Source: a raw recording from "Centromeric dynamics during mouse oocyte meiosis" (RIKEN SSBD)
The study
Confocal time-lapses of live mouse oocytes in meiosis, on SUMO, PIAS ligases, Sgo2 and PP2A at centromeres, and on centromeric cohesion.

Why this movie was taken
It is one of several recordings of Sgo2+/+ oocytes expressing mNeonGreen-PIAS1(dn)-CENP-C, a dominant-negative (C350S) form of the SUMO ligase PIAS1 targeted to kinetochores by CENP-C. Others show mNeonGreen-CENP-C without PIAS1(dn), presumably the control. Left panel: fluorescence; green is the fusion, magenta is H2B-mCherry (chromosomes). It is a maximum projection of 21 planes 1.2 µm apart, so depth is lost and objects at different heights may overlap. Right panel: transmitted light, middle plane only. Field 30 µm, 0.068 µm per pixel; 300 frames about 1.81 min apart, 0 to 540.4 min from the first frame. The meiotic stage at the first frame is not recorded. 74 frames are missing and black. Jumps of the whole field are probably microscope re-centring. Images are smoothed with fixed contrast; bleaching is uncorrected, so slow dimming may not be biological.

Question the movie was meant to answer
How do the chromosomes and the kinetochore-targeted signal behave over time in an oocyte expressing PIAS1(dn)-CENP-C, and does this differ from oocytes expressing CENP-C alone?

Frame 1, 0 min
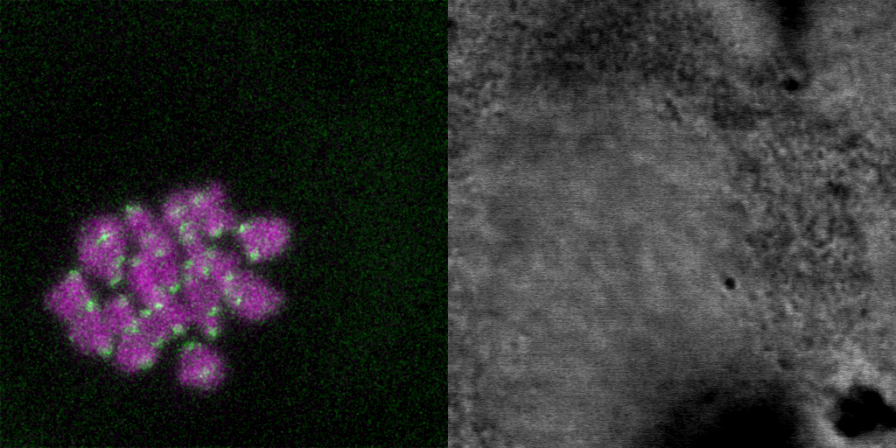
This is a mouse oocyte in meiosis I, most likely in late prometaphase or metaphase with its plate tilted toward the viewer. Its chromosomes are condensed and individualised: H2B-mCherry marks a loose cluster of chunky bodies about 17 by 14 µm, with a few standing slightly apart at the edge. CENP-C-only oocytes show a similar loose disc of separate bodies, about 16 µm across, when a metaphase I plate is seen face-on, so the looseness does not show failed alignment. The bodies are probably bivalents, homologous pairs held together by crossovers and by cohesion along their arms; overlap in the projection prevents a count toward the expected 20. The PIAS1(dn)-CENP-C fusion has reached kinetochores, forming discrete puncta, some at opposite sides of one body, as expected for the two homologues' kinetochores. The granule-poor cytoplasm around them fits a spindle, but without a tubulin marker I cannot tell.

Normally, microtubules capture kinetochores and align the bivalents. Separase then cleaves arm cohesin, releasing the homologues, while Sgo2 and PP2A protect centromeric cohesin so that sister chromatids stay paired until meiosis II. Mouse oocytes without Sgo2 still part their homologues, but sisters then fall apart in anaphase I and cannot form tension-bearing attachments in meiosis II [PMC5612927]. PIAS ligases attach SUMO to target proteins. The C350S mutant should block this locally at kinetochores, possibly affecting Sgo2-PP2A or cohesion.

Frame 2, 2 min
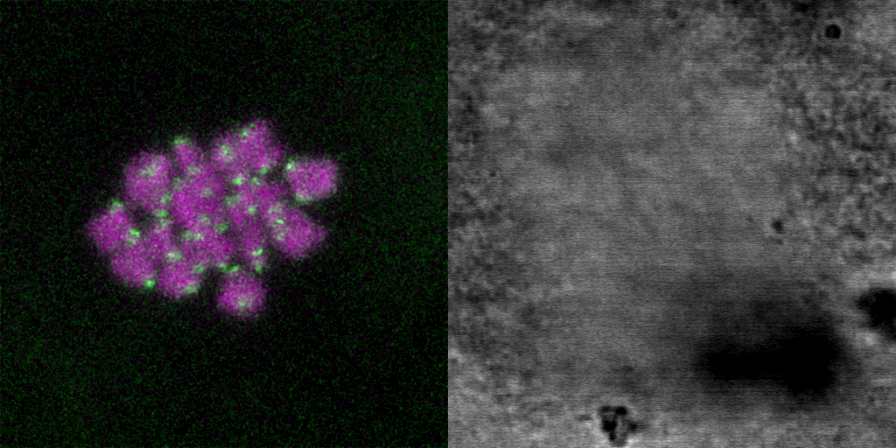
The bivalents hold their arrangement over these two minutes. The whole cluster has shifted by about 5.4 µm, but the surrounding cytoplasm shifted by the same amount, so this is re-centring and not chromosome transport. With that discounted, the chromosomes have kept their neighbours: the bodies at the edge still lie slightly apart, and the cluster is still roughly 16 to 17 µm across.

PIAS1(dn)-CENP-C puncta also stay on the same bodies, as expected for a stably bound kinetochore protein. On the outlying bodies, two separate puncta can be followed from one frame to the next, which supports reading these as bivalents with their homologous kinetochores apart. Small changes in punctum brightness are within noise or slight tilting.

This stillness fits bivalents already held in place on a spindle, whose plate is seen obliquely. Two minutes are too short to suggest any PIAS1(dn) effect.

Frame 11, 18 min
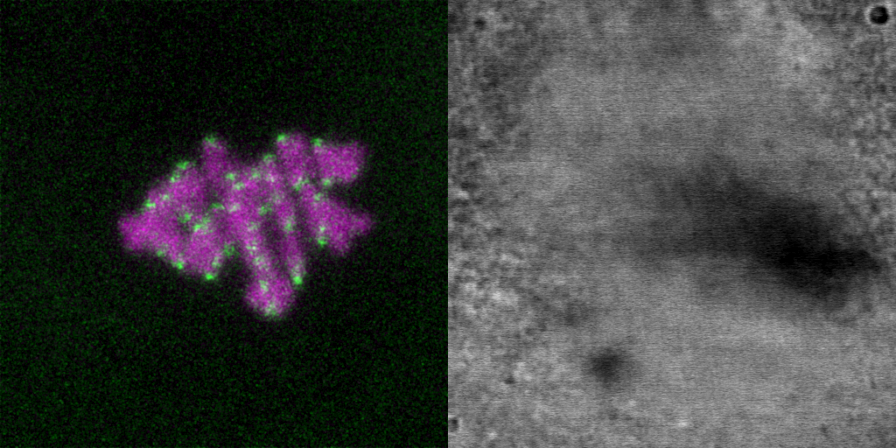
The bivalents are probably already held under tension between opposite spindle poles, and their plate is turning from an oblique view toward a side view. Between 4 and 11 min several central bodies change from rounded outlines to slanted rods lying nearly side by side, and by 14 to 18 min more PIAS1(dn)-CENP-C puncta sit at rod ends and along the two long edges of the group, as expected for homologous kinetochores facing opposite poles. The group keeps its length of about 17 µm while its width falls from nearly 14 to about 12 µm, which fits a thick disc tilting better than chromosomes travelling. Metaphase I plates in CENP-C-only oocytes switch between such views within tens of minutes.

On two bodies at one end of the cluster, paired kinetochores face the interior while the chromatin points outward, an arrangement described in other mouse oocytes for bivalents at the rim of the spindle.

Fresh microtubule pulling could also straighten bivalents into rods, and some long rods may be overlapping bivalents. Either way, PIAS1(dn)-CENP-C does not visibly prevent homologous kinetochores from facing opposite sides.

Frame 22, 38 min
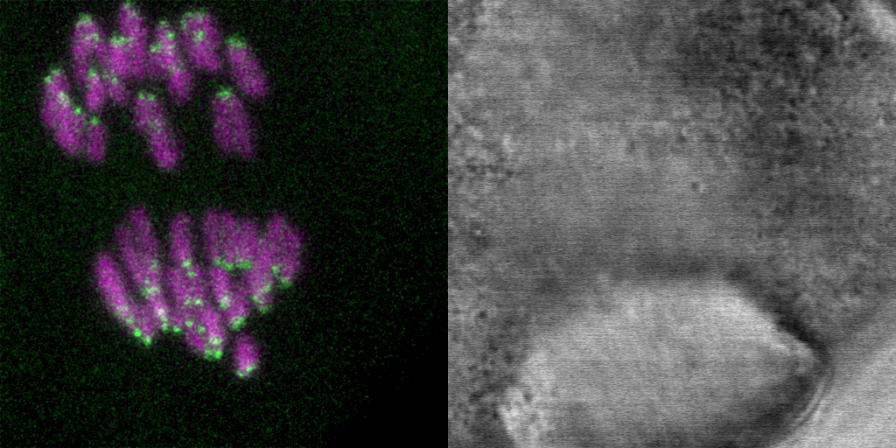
The oocyte has entered anaphase I, separating its homologues, probably because APC/C-activated separase has cut arm cohesin. At 25 and 29 min the bivalents are still joined, stretched between kinetochores. At 33 min the group loosens, and by 34 min PIAS1(dn)-CENP-C marks opposite outer edges of two interleaved sets. By 38 min the sets are parted by about 3 µm of chromatin-free space, with kinetochores leading and arms trailing, as expected for poleward pulling on mouse chromosomes with end-located centromeres. The slanted rods seen before were therefore bivalents under tension.

No chromosome lies in the gap, although a few trail within their sets. Some leading ends carry closely paired puncta, consistent with sisters staying joined, but the projection cannot confirm this for every chromosome. One set now reaches toward a clear, granule-poor region at the cell edge, possibly the start of polar body extrusion. PIAS1(dn)-CENP-C evidently does not block homologue separation here. Orderly homologue separation does not show that centromeric protection is intact, because mouse oocytes without Sgo2 also part homologues normally [PMC5612927].

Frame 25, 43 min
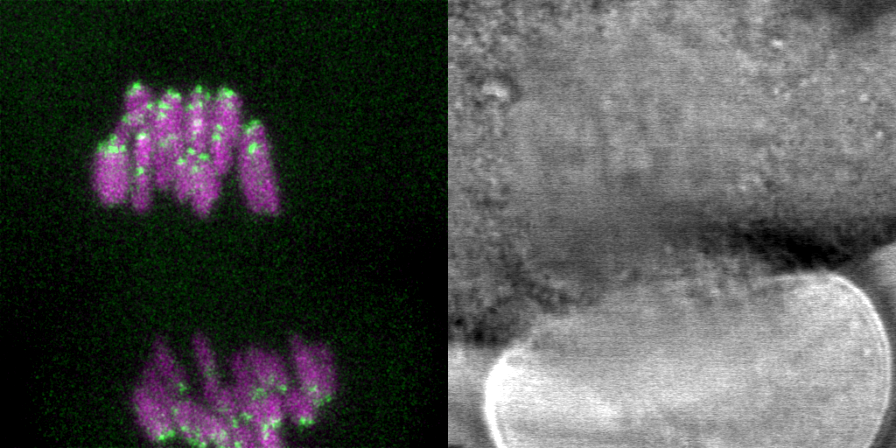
The oocyte is completing the poleward separation of its homologues. Chromatin-free space between the sets grows from about 3 µm to 7 µm by 40 min, then slows to reach 8 µm at 43 min. Much of that first jump comes from the trailing chromosomes of the retained set catching up with their set, since the leading kinetochores move apart by only about 2 µm. Kinetochore fibres are probably shortening while the spindle elongates a little. The retained set also narrows from about 15 to 12.5 µm, as expected for convergence on a pole. PIAS1(dn)-CENP-C still marks the leading ends, and no chromosome is left in the gap.

The granule-free region has become a rounded lobe around the outer set, notched on both sides near the gap. This is probably the first polar body being pinched off, which strengthens my earlier guess. One small chromosome leads the outer set and leaves the field as the view shifts, so its fate cannot be judged.

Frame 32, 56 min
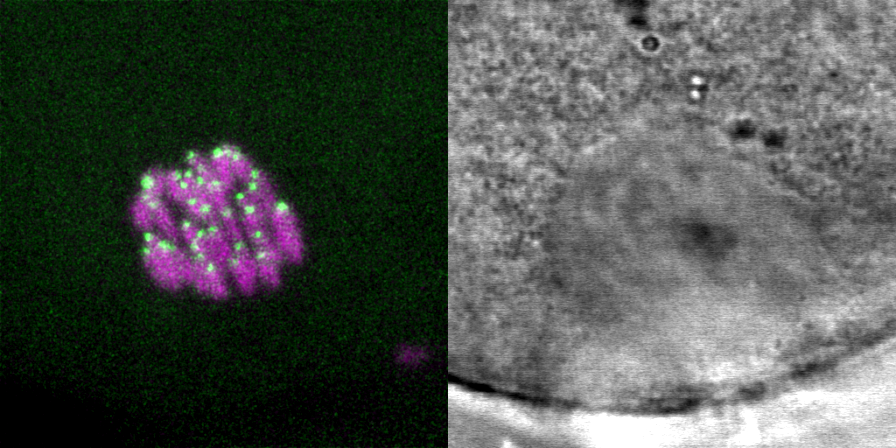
The oocyte is finishing meiosis I, and its retained chromosomes are gathering rather than travelling further poleward. An outlying chromosome joins its neighbours by 45 min, narrowing the set from about 12.5 to 11 µm, and the set then rounds up. Individual rods stay distinct, fitting the known passage into meiosis II without full decondensation.

PIAS1(dn)-CENP-C puncta spread from the leading edge across the set, probably because kinetochores are losing their shared poleward pull, though tilting of the set toward the viewer would look the same. Some puncta remain closely paired, but overlap prevents judging sister cohesion.

The projected gap shrinks from 8 to under 4 µm by 51 min, then most of the outer set leaves the imaged volume, so the division axis is probably tilting in depth, not the homologues rejoining. A continuous boundary now crosses below the retained set, suggesting cytokinesis has advanced, but the changed plane means I cannot confirm the polar body has sealed off.

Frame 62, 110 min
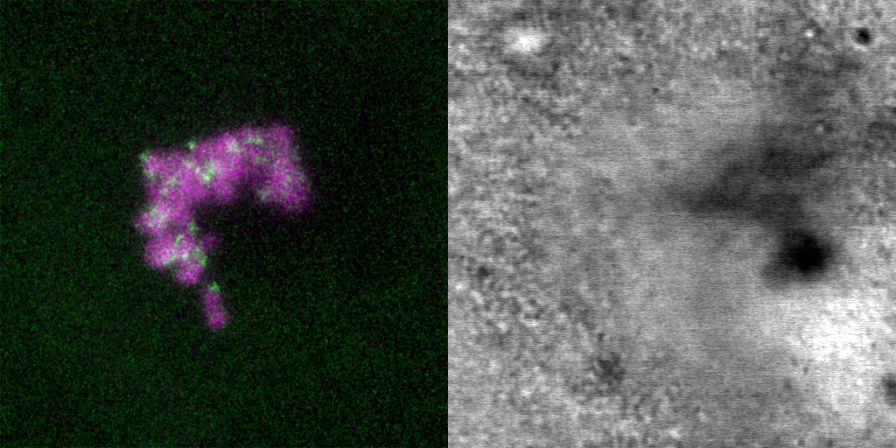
The oocyte appears to be passing from telophase I into prometaphase II, without decondensing its chromosomes into an interphase nucleus. The retained set first compacts, narrowing from about 11 to about 10 µm by 74 min, and individual rods become hard to resolve. Many PIAS1(dn)-CENP-C puncta again line its rounded side, with arms protruding opposite, so the earlier spread was probably mostly tilt, not lost poleward orientation.

By 92 min the cluster is loosening, and by 110 min the chromosomes form an open arc around a hollow about 5 µm wide, within granule-poor cytoplasm. They are probably being pushed and pulled around a reassembling meiosis II spindle. A CENP-C-only oocyte opens into a similar arc about as long after anaphase I, so this step looks normal.

One chromosome at the arc's end may be losing its sister cohesion. At 92 to 99 min it is V-shaped, two rods meeting at closely spaced puncta, as expected for a sister pair joined at its centromeres. By 105 min the rods have come apart, each with its own punctum; one stays with the group and the other ends up outermost, its punctum facing the group. Two overlapping neighbours drifting apart would look the same, and missing frames interrupt the sequence. The puncta are dimmer, but so is H2B-mCherry, so bleaching or depth is likely.

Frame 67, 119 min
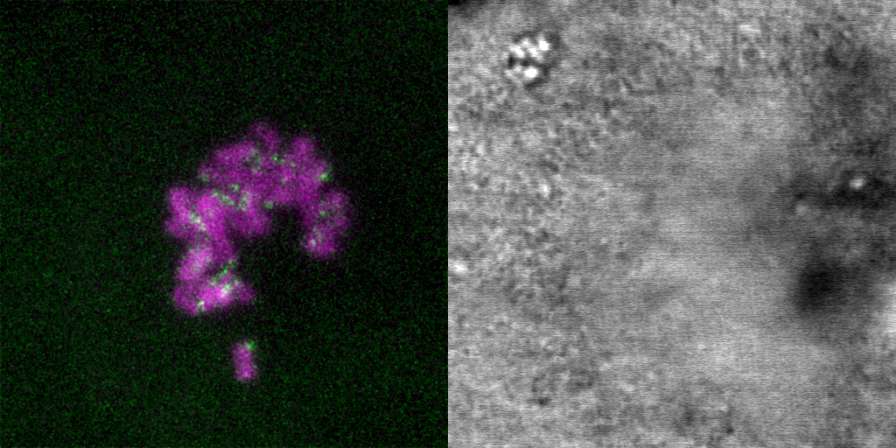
The chromosomes are spreading further as the oocyte moves through what is probably prometaphase II. H2B-mCherry shows the arc expanding from about 12 by 11 µm to roughly 12.5 µm each way around a persistent hollow, and more individual rods now project from its outer edge. A growing spindle is the likely cause, although rotation could also open the arc.

The outlying body, one of the two rods of the former V, moves steadily away from the group: the space between them is about 0.3 µm at 112 min, 0.9 µm at 114, 1.6 µm at 117 and 2.2 µm at 119 min. Its PIAS1(dn)-CENP-C signal stays toward the group while its chromatin points away, so it is not being pulled outward by its kinetochore. Pushing on its arms, spindle expansion or turning in depth are more plausible.

This rod is small and carries one end punctum, so it is a good candidate for a single chromatid that has lost its sister. A small, intact pair with unresolved sister kinetochores remains possible, because mouse chromosomes differ widely in size.

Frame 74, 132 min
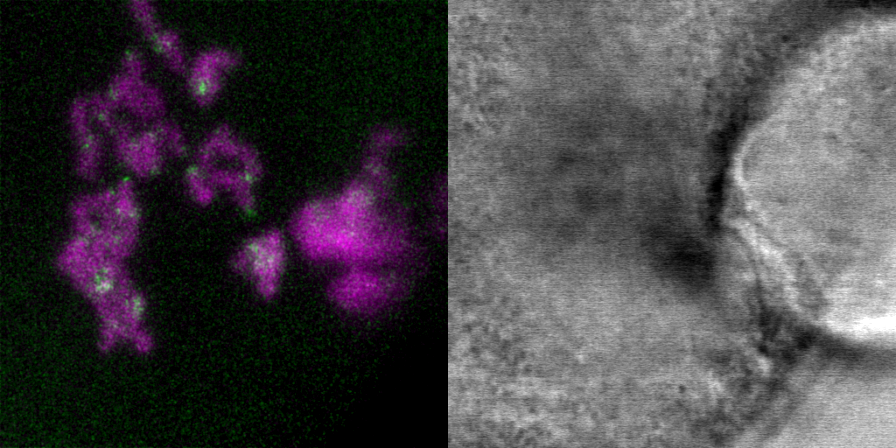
The oocyte's retained chromosomes are scattering instead of gathering, presumably during prometaphase II spindle assembly. The main arc elongates from about 13 to 16 µm by 123 min, when a chromosome group breaks from its end. After the missing frames, several groups span at least 23 µm and extend beyond the field. The oocyte has clearly turned or been re-centred, which may exaggerate the spread and prevents me from following the outlying body. Spindle growth without stable, balanced kinetochore attachment is a plausible cause. A CENP-C-only oocyte also scattered its chromosomes about 110 min after anaphase I, so scattering at this stage is not by itself a PIAS1(dn) effect; what matters is whether the chromosomes regather and align.

PIAS1(dn)-CENP-C still marks most groups. Splayed arms on one group could be sister chromatids joined at their centromeres, but overlap prevents judging cohesion.

Beside them, a rounded cell with a distinct boundary is almost certainly the first polar body. The bright, merged H2B-mCherry mass overlying it is probably the outer homologue set, supporting the earlier view that the sets did not rejoin. The double-looking boundary suggests cytokinesis is complete, though one plane cannot prove it.

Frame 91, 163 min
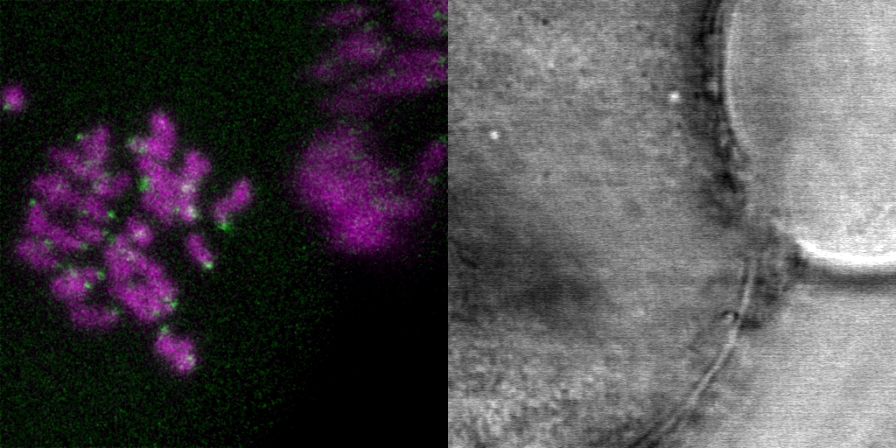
The retained chromosomes are gathering again but still not aligning. Their spread of over 23 µm falls to a main group of about 12.5 by 14.5 µm by 152 to 163 min, with stragglers left outside and no plate. The scattering I described was therefore transient; rotation may account for part of this compaction. A prometaphase II spindle that is pulling chromosomes inward without yet balancing them is the likely cause.

One straggler, if it is the same body throughout, closes a gap of about 5 to 6 µm to under 1 µm between 152 and 163 min. Its PIAS1(dn)-CENP-C punctum faces the group, as expected if microtubules pull it by its kinetochore.

More separate short rods are now resolved, and two beside the group seem to carry one end punctum each. They could be prematurely separated sister chromatids, which would implicate lost centromeric cohesion, but tightly paired sisters seen side-on would look alike, and overlap prevents a count against the expected 20.

The polar body's chromatin stays apart beyond the cell boundary.

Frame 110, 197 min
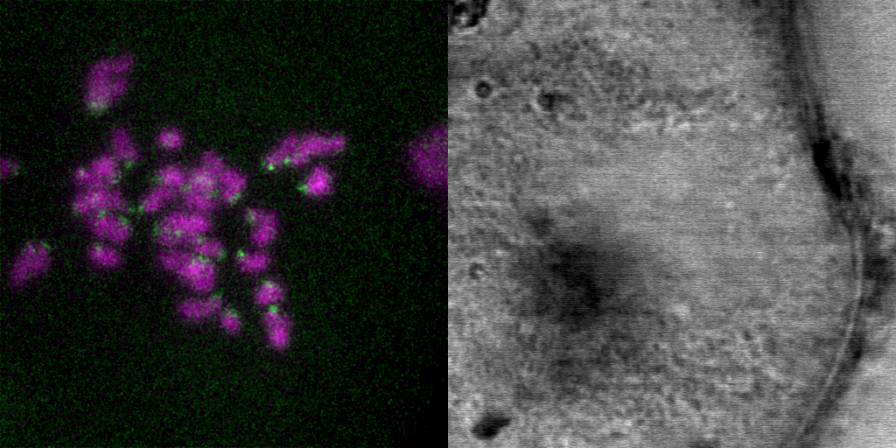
The retained chromosomes have spread again instead of forming a metaphase II plate, so the gathering I described at 163 min was not lasting progress. By 186 min they scatter over about 20 µm as mostly separate rods. By 197 min the main group is somewhat tighter, near 14 µm, but bodies still lie several micrometres away on different sides. Probably kinetochores are repeatedly gaining and losing attachments, or pulling from only one pole, in a spindle occupying the granule-poor cytoplasm. Turning in depth could contribute, and missing frames prevent tracing individuals.

This is where the oocyte begins to differ from CENP-C-only ones. It is now about 165 min past anaphase I, a time by which two such oocytes had drawn their chromosomes into a single group 11 to 14 µm long, one of them already a narrow plate.

I distinguish roughly 30 bodies at 184 min and 25 at 197 min, several short and rounded, against 20 expected sister pairs. This favours some prematurely separated sisters, hence weakened centromeric cohesion, but splayed arms of one pair would be counted twice. Indeed, two bodies at the group's edge meet at a bright PIAS1(dn)-CENP-C signal, as expected for sisters still joined. Cohesion loss therefore remains likely but not shown.

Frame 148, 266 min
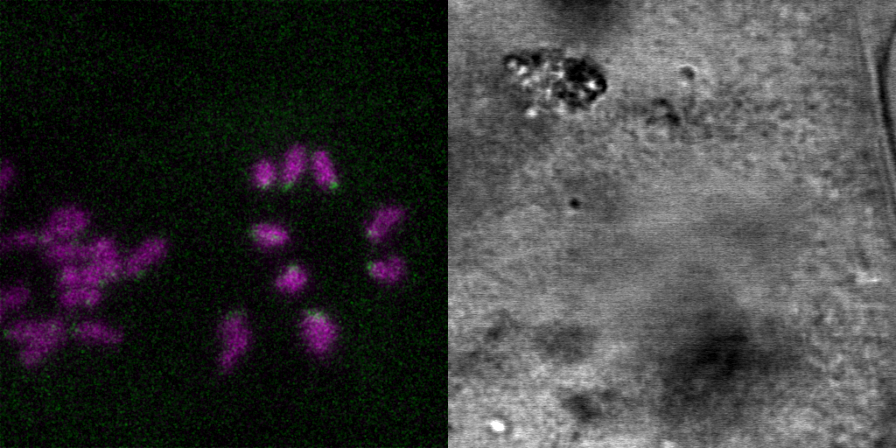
The retained chromosomes have split into two groups without first forming a metaphase II plate. Their spread stretches from about 20 µm at 208 min to at least 27 µm at 231 min. By 255 min a crowded group stands apart from about eleven scattered bodies, and by 266 min about 6 µm of chromatin-free space divides them, with part of the crowded group out of view.

In the looser group, most PIAS1(dn)-CENP-C puncta face a shared interior while the arms point outward. That rosette suggests kinetochores drawn toward a common pole, although the spindle is unlabelled. Single chromatids that have lost their sisters would behave this way, because they cannot be balanced between two poles; mouse oocytes without Sgo2 likewise fail to make tension-bearing attachments in meiosis II [PMC5612927]. Intact pairs attached to one pole, or a multipolar spindle, could look the same. Ordinary anaphase II is less likely with no preceding plate.

This makes simple cycling of attachments, my 197 min reading, less adequate. Two CENP-C-only oocytes had one aligned or compact group by about 195 min after anaphase I, and neither formed a rosette; this oocyte is now about 235 min past it. Cohesion loss gains support, but most bodies' sisters remain unresolved.

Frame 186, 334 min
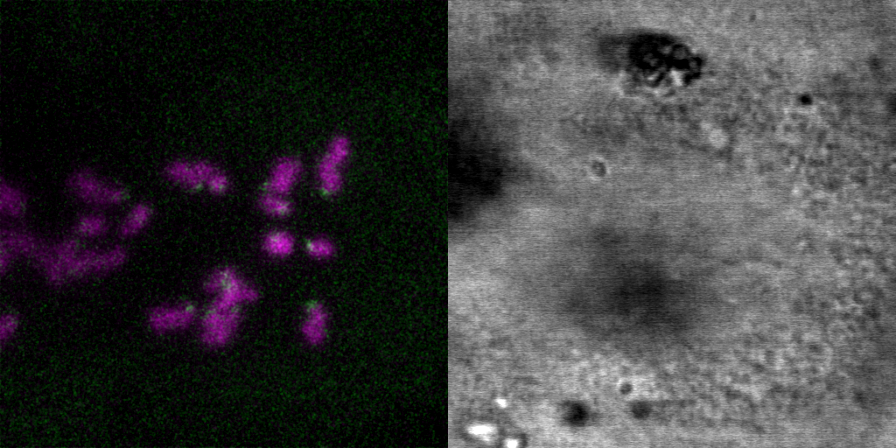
The retained chromosomes remain unaligned about five hours after anaphase I began, and the space between their two groups opens and closes repeatedly. By 277 min bodies bridge the gap; by 296 min it is over 5 µm wide again; by 305 to 311 min the chromosomes form a loose chain about 30 µm long; at 324 min a gap of about 7 µm appears, and it is bridged to under 3 µm by 334 min. This reversibility argues against anaphase II and weakens my reading of two settled groups. Turning of the oocyte could change the apparent gap, but bodies are also seen within it.

In the looser group, many PIAS1(dn)-CENP-C puncta still face a clear interior with arms outward, although the bodies rearrange. The smooth, granule-poor zone runs along the scatter, so chromosomes probably line an elongated meiosis II spindle, held along its sides or near poles without balanced tension.

Small bodies with a single end punctum could be separated sister chromatids, while adjoining pairs sharing signal look like intact sisters. Partial cohesion loss would give such a mixture, but so would overlap or faulty attachment of intact pairs.

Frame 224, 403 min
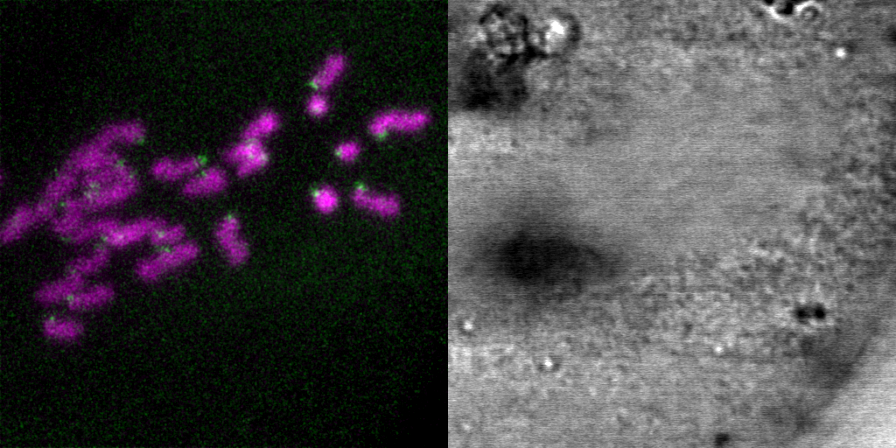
The oocyte still forms no metaphase II plate, and its chromosomes keep redistributing along what is probably an elongated spindle. At 345 to 358 min about fifteen bodies surround a clear interior, most with PIAS1(dn)-CENP-C puncta facing inward. By 380 to 392 min most of these have left it and crowd together with the other group as nearly parallel rods, but a smaller rosette of about six bodies persists nearer the cortex, kinetochores still converging. Rods stretch out between the two again by 403 min over at least 28 µm, along the granule-poor zone toward the cell edge.

The outermost bodies keep their kinetochores toward the group and their arms toward the cortex. Anaphase II pulling toward that edge would put the kinetochores in the lead, so these chromosomes are more likely gathered around a pole or tethered from behind. No second polar body appears.

I distinguish about 24 bodies, with others possibly out of view. Many are short rods with one end punctum, which supports some sister separation. Adjoining rods sharing bright signal could still be intact pairs, and projection overlap leaves the extent of cohesion loss unresolved.

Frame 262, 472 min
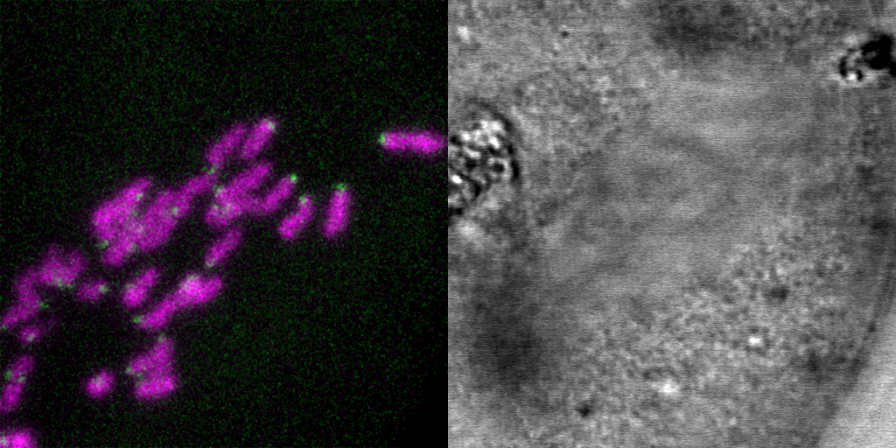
The retained chromosomes again gather into a rosette and then redistribute along the spindle axis, still without a metaphase II plate or second polar body. By 427 to 437 min about a dozen bodies sit 3 to 4 µm from the crowded group, most with PIAS1(dn)-CENP-C puncta facing a shared interior. The rosette is therefore recurrent. At 448 min bodies bridge the gap, and by 461 min most join an elongated band, leaving an outlier nearer the cortex, its kinetochore still facing the group.

By 472 min many rods lie roughly parallel to the granule-poor zone, the presumed spindle. Some have their end punctum toward the cortical end, others toward the opposite end, as expected if they are pulled toward different poles. Mouse oocytes without Sgo2 lose sister pairing in anaphase I and then cannot form tension-bearing attachments in meiosis II [PMC5612927], so this pattern favours sister separation here, although individuals cannot be traced across.

Two rods that looked like joined sisters were not: separate at 423 min, they lie side by side at 427 min, each with an end punctum, and are apart again by 428 min. Single rods therefore meet and part within minutes, and a side-by-side pair in one frame is weak evidence for retained cohesion.

